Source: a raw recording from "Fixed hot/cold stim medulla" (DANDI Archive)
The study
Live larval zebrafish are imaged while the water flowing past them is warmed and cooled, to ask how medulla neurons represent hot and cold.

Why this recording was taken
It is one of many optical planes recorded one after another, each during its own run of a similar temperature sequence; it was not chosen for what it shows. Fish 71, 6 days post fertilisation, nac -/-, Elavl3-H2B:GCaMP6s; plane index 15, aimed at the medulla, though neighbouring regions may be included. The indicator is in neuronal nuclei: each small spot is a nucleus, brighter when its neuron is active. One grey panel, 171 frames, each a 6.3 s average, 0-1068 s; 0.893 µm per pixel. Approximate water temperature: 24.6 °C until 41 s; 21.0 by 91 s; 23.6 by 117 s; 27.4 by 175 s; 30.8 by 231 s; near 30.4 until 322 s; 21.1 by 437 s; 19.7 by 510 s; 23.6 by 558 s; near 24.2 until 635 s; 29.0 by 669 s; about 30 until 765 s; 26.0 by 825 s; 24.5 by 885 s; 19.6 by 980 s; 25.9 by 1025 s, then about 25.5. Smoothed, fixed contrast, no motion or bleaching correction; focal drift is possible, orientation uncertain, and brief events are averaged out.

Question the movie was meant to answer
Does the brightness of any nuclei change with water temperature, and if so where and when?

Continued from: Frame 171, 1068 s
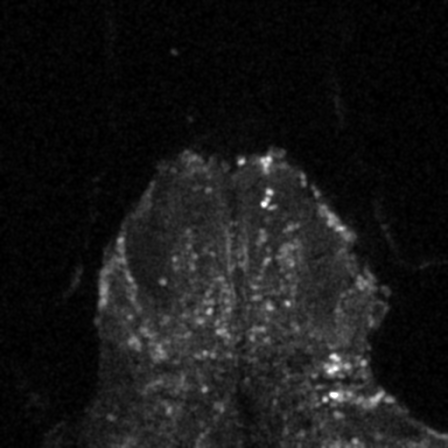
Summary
Larval zebrafish sense water temperature partly through skin sensory endings whose signals reach the hindbrain. In earlier work, medulla neurons converted this input into heating and cooling signals. Here, Elavl3-H2B:GCaMP6s reported sustained neuronal activity as slow brightening of nuclei. The tapered end of the section is probably caudal, since it narrows into the spinal cord in other planes.

Cold was the clearest drive. Neurons along the lateral rims of both halves brightened in all three coolings, to about 1.4, 1.8 and 1.5 times their early baseline, and fell back in warmer water, while the neuropil changed by only 3–7%. A denser-side pair, one nucleus beside the midline compartment and one at the oval cluster's edge, did the same (75–107, 421–528 and 911–993 s). A few cells were brighter in heat. Caudal-tip neurons rose when leaving heat (339 and 817 s), but also during the last rewarming. A transverse row, paramedian groups and a caudal column fired in shared bouts at many temperatures (38, 101, 339–415, 465–515, 572, 811, 898–905 and 942 s).

The brain changed depth with each warming and cooling, so only frames with similar anatomy can be compared.

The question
Yes, for some nuclei, mainly in the cold. At about 20 °C (484–509 s) nearly half of the nuclei were over 40% brighter than at 24 °C (597–635 s), and about 1% were that much dimmer; two periods near 24 °C differed by that much in the upward direction in only 1% of nuclei. The third cooling gave a smaller effect, about a fifth of nuclei, and another plane of this fish gave a quarter to a third. The best cold candidates are the lateral rims, especially on the less dense side, and the denser-side pair, which were near baseline at 622–635 and 1056–1062 s. Against pure cold tuning, the nucleus beside the compartment was also modestly bright in hot water. A nucleus beside the midline on the denser side was bright on both hot plateaus (270–320 and 754–767 s), faded as cooling began and was dim at other times in similar anatomy: the best heat candidate. The most caudal rim nucleus on the other side was often bright above about 27 °C, but also at 31 and 886 s near 24.5 °C. I saw no broad response to sustained heat. Cell identity across depth shifts is not proven, and a small direct effect of temperature on the indicator is possible.

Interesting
1. Nuclei in the row, paramedian groups and caudal column on both sides brighten together in bouts, twice just after the tissue blurs (565–572 and 936–942 s). They could belong to a swim or arousal circuit. I am fairly sure the activity is shared, but unsure of its cause. In other larvae, water temperature alters how long activity persists in a hindbrain circuit that steers swimming (PMC10171858), so temperature could shape bouts without being encoded. Tail recording with faster imaging, with and without stimuli, would test this.

2. Pairs of nuclei flanking the gap light up at 119, 540 and 1043 s, each during or just after a rewarming, but are dim at other times in similar anatomy. They could signal warming from cold, or join occasional bouts. Confidence is moderate for activity and low for tuning. Repeated steps with volumetric imaging would decide.

3. The gap opened in all six warming ramps and closed again on plateaus. The main anatomical change followed the rate of temperature change, with a correlation of about 0.88 at a lag near 13 s, and another plane of this fish behaved the same way. Thermal movement of the preparation is the likeliest cause. It means that cells tuned to heating or cooling rate are easily mimicked here. A temperature-insensitive structural label, or refocusing during ramps, would separate the causes.

